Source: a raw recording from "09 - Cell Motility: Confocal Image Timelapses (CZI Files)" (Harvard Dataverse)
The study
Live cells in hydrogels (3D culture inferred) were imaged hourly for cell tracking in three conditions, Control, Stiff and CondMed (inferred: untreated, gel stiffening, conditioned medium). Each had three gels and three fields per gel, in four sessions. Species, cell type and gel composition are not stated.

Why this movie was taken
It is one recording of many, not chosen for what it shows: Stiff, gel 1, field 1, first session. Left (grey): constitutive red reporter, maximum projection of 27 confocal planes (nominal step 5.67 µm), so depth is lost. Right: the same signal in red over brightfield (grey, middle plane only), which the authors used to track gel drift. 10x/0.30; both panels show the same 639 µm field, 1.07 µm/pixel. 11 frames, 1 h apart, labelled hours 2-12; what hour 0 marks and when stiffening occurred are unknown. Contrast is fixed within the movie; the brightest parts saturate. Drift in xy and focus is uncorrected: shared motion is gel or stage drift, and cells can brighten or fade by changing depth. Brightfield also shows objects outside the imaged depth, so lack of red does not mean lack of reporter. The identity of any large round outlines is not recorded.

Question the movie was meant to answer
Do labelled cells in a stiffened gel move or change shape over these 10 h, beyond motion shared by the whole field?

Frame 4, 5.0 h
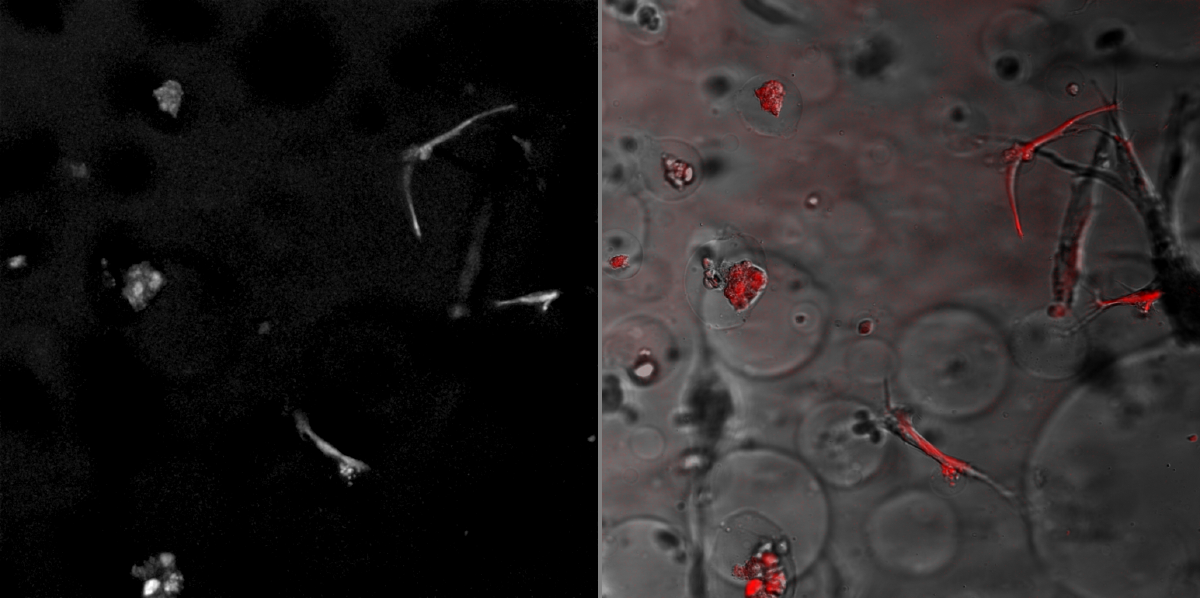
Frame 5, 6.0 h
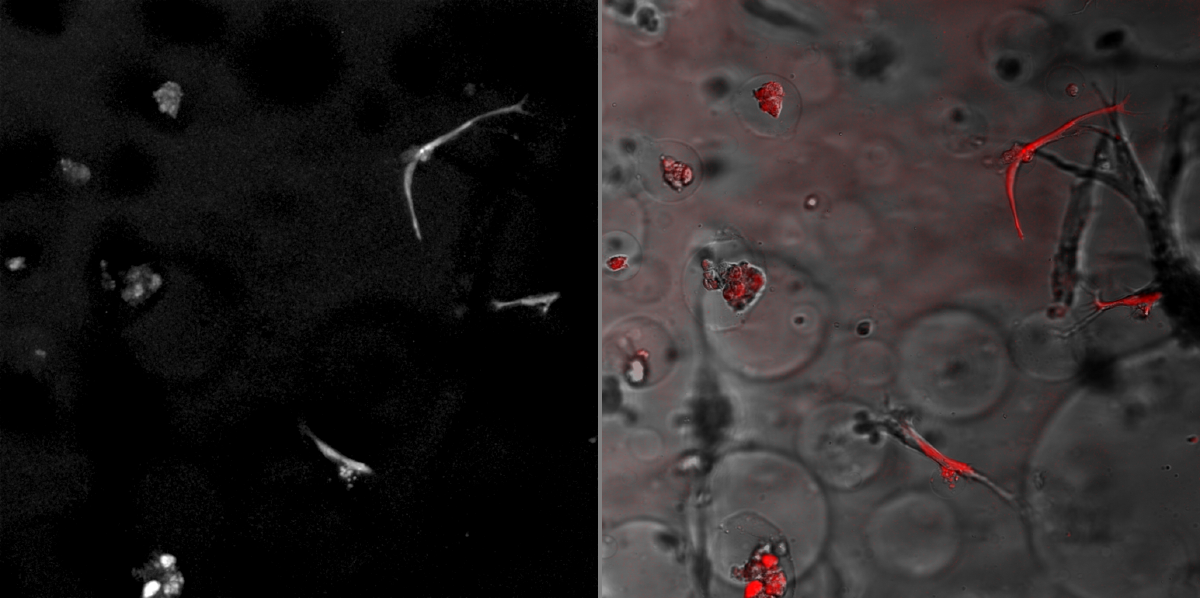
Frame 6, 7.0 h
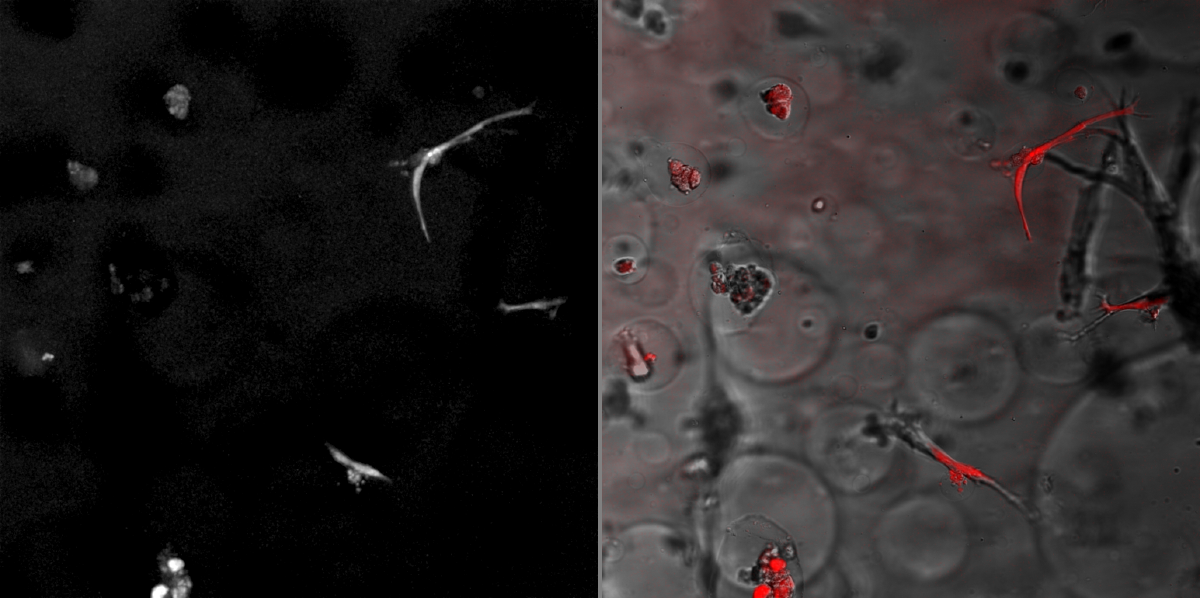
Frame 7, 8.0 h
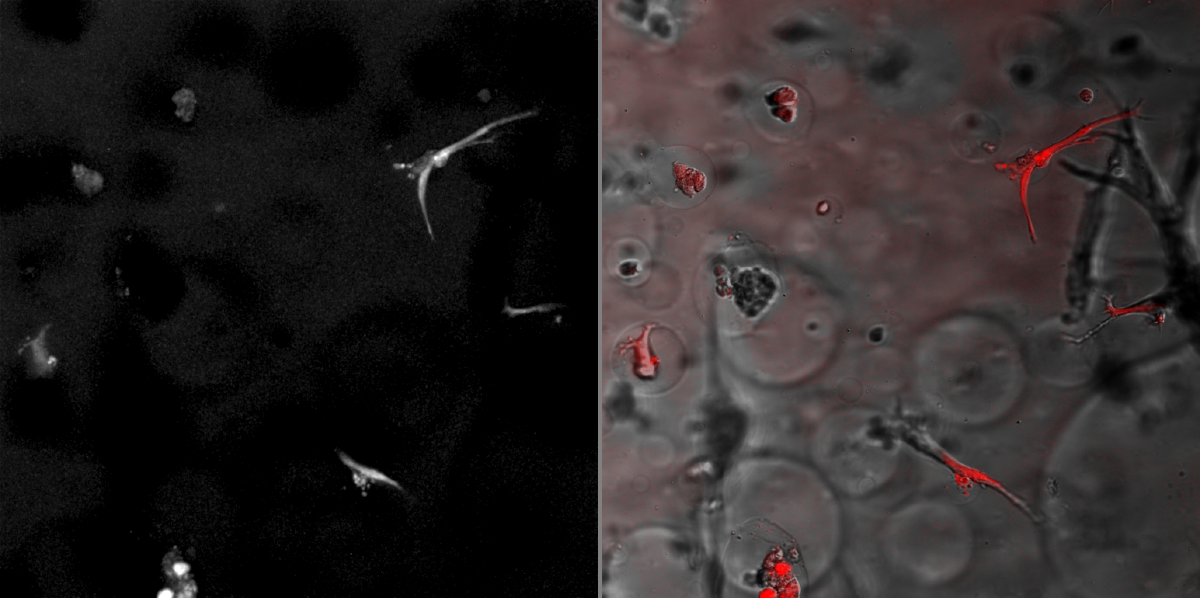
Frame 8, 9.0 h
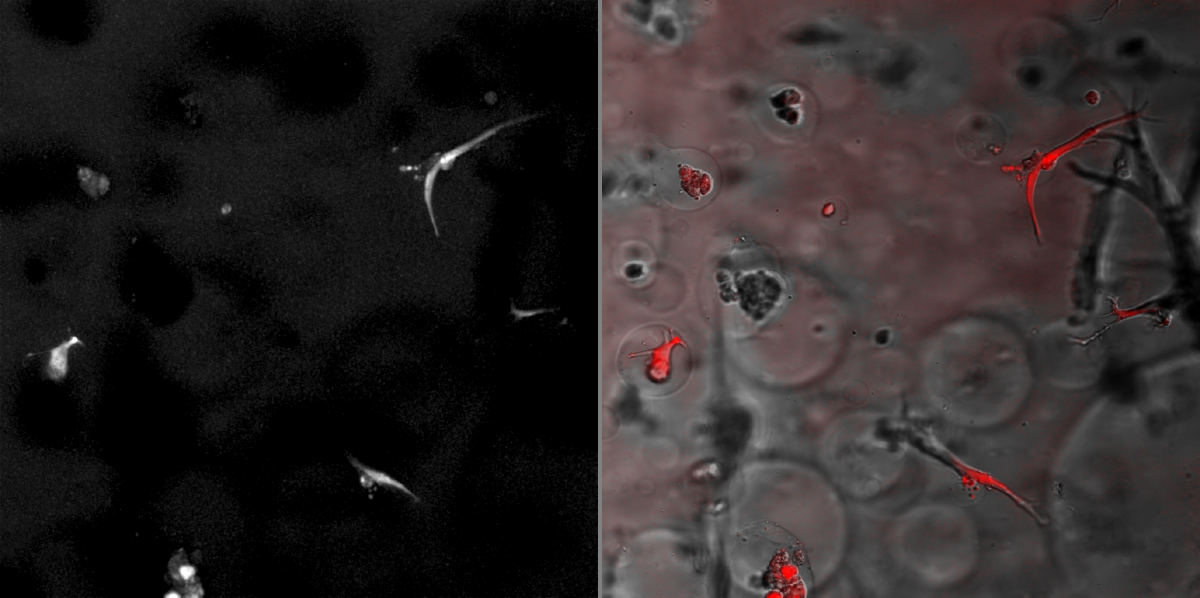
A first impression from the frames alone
One cell extends and withdraws processes repeatedly for hours without crossing the round outline. Seen: a compact refractile body tilts, stands up, shows beaded tips at 7 h, an upright process plus side arm at 8 h, a lean with a straight beaded thread at 9 h, a teardrop at 10 h, a T-shaped tip at 11 h and a thicker neck at 12 h. Every visible process stays within the outline, and the T arms spread close to it. At 10 h the side thread is missing from brightfield too, whereas other cells keep their brightfield outlines for hours after losing reporter, so real withdrawal is favoured. Inference: the cell may be searching a soft or fluid pocket whose wall it cannot enter, rather than moving through gel. A branched cell standing along the optical axis and sliced serially is the main rival explanation.

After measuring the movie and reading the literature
A cell reshapes its arms inside a pocket
In a gel meant to be stiffened, one cell inside an 81-micrometre round outline gains and loses arms between hourly frames, and none of its visible arms passes the outline, which is probably ordinary arm movement seen in an unusual place.

What could not be tested comes first. The raw z-stacks are needed to trace each arm, and they are not available; the images are maximum projections plus one brightfield plane, sampled hourly, while the gel drifts in x, y and focus. Projection and drift could produce much of what was described before 8 h, when the cell is still entering the imaged slab (red near background at 2-5 h). The early tilting is therefore not confirmed.

Later the case is better, for one cell in one movie. Registered to its outline (radius 40.7 um), it has an upright process and side arm at 8 h, a left thread and right arm at 9 h, a teardrop at 10 h, a T-shaped tip at 11 h and a plain tip at 12 h. The thread falls to background between 9 and 10 h. The left half of the T-bar goes 13, 114, 12 in red at 10, 11 and 12 h, and brightfield contrast follows. A static structure swept by focus should behave like the rest of the field, where 42 of 49 small red features last at least 3 h; outside the target no feature in that census came and went within two hours, though one other region had a 5-pixel flash at 4 h.

Some measurements weaken this. Focus is still drifting at 9-12 h. Red mask overlap does not single out the cell, and its loss at 11-12 h lies within the neighbours' range; only its gains at 9-11 h stand out. Brightfield similarity is lowest for the target among seven whole patches, but less so when re-centred, and an edge-cut cluster also scored low. I put real extension and withdrawal at about 78%. 'Repeatedly' means three losses and two gains at most, some of which may be one swinging arm.

No visible arm passes the outline, and the 11 h tip is flush with it. That the wall is a barrier is untested. In two other movies strands already extend across or beyond outlines at the first frame; no crossing was watched, and those outlines may differ. A fluid interior has no support: a granule holds its place relative to the wall, though it may be stuck.

None of five other movies showed a clear second example in a coarse screen, so nothing is said about conditions. The record does not mention it and no source paper was found. The nearest paper opened, PMC3857815, shows cells extending and retracting protrusions in synthetic 3D gels; what is left is a single example inside a round outline.

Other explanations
1) Static branched cell swept by focus: likely for 2-7 h, contributes at 7-9 h; as the whole account of 9-12 h about 13%. For: ongoing drift and fading neighbours. Against: the dwell test and gain-then-loss of the T-bar. Not excluded without raw stacks. 2) Tilt or rotation of a branched cell: could turn the 9 h thread and right arm out of view; poorly explains the T-bar coming and going while the body outline holds; about 9% as the whole account. The two 9-10 h losses may in part be one swing. 3) Dying or blebbing cell: beaded tips and refractile body fit; wall-spread tip does not; overlaps with 'best' and is not excluded, about 5%. 4) Wall as barrier, or too short a movie, or preference for easier space: cannot tell.

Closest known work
Nearest opened: PMC3857815 (keyword passages): dermal fibroblasts and HT-1080 cells in MMP-degradable PEG gels, 10 min frames, with protrusion extension, rear release and secondary protrusions that retract. Same: arms extend and retract in a synthetic 3D gel. Differs: the cells migrate through the gel, with no round cavity. Left as new: one instance inside a round outline, with a tip flush with it. PMC9980292 (passages): lung fibroblast protrusion number and length in a synthetic lung gel, endpoint; no cavities in the passages read. PMC7984637 (one passage): rear retraction modelling. Not opened, abstract openings only: PMC5719012 (single stem cells in 3D microniches of set shape); PMC10724141 and PMC11378911 (Rho GTPases in protrusion and retraction).

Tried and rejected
Circle fits at 12 h and the 6 h red measurement (other objects included) discarded. Cross-movie screen by low brightfield similarity was not selective (Control Gel2 median 0.86, CondMed 0.79; many edge objects), so no frequency by condition is claimed. First dwell listing was cut off at the output limit and mixed in background; replaced by the full census in a check. My earlier phrase 'near-constant focus' was wrong and is withdrawn. Red mask IoU as a sign of unusual change: rejected, neighbours are as low. First registration script failed.

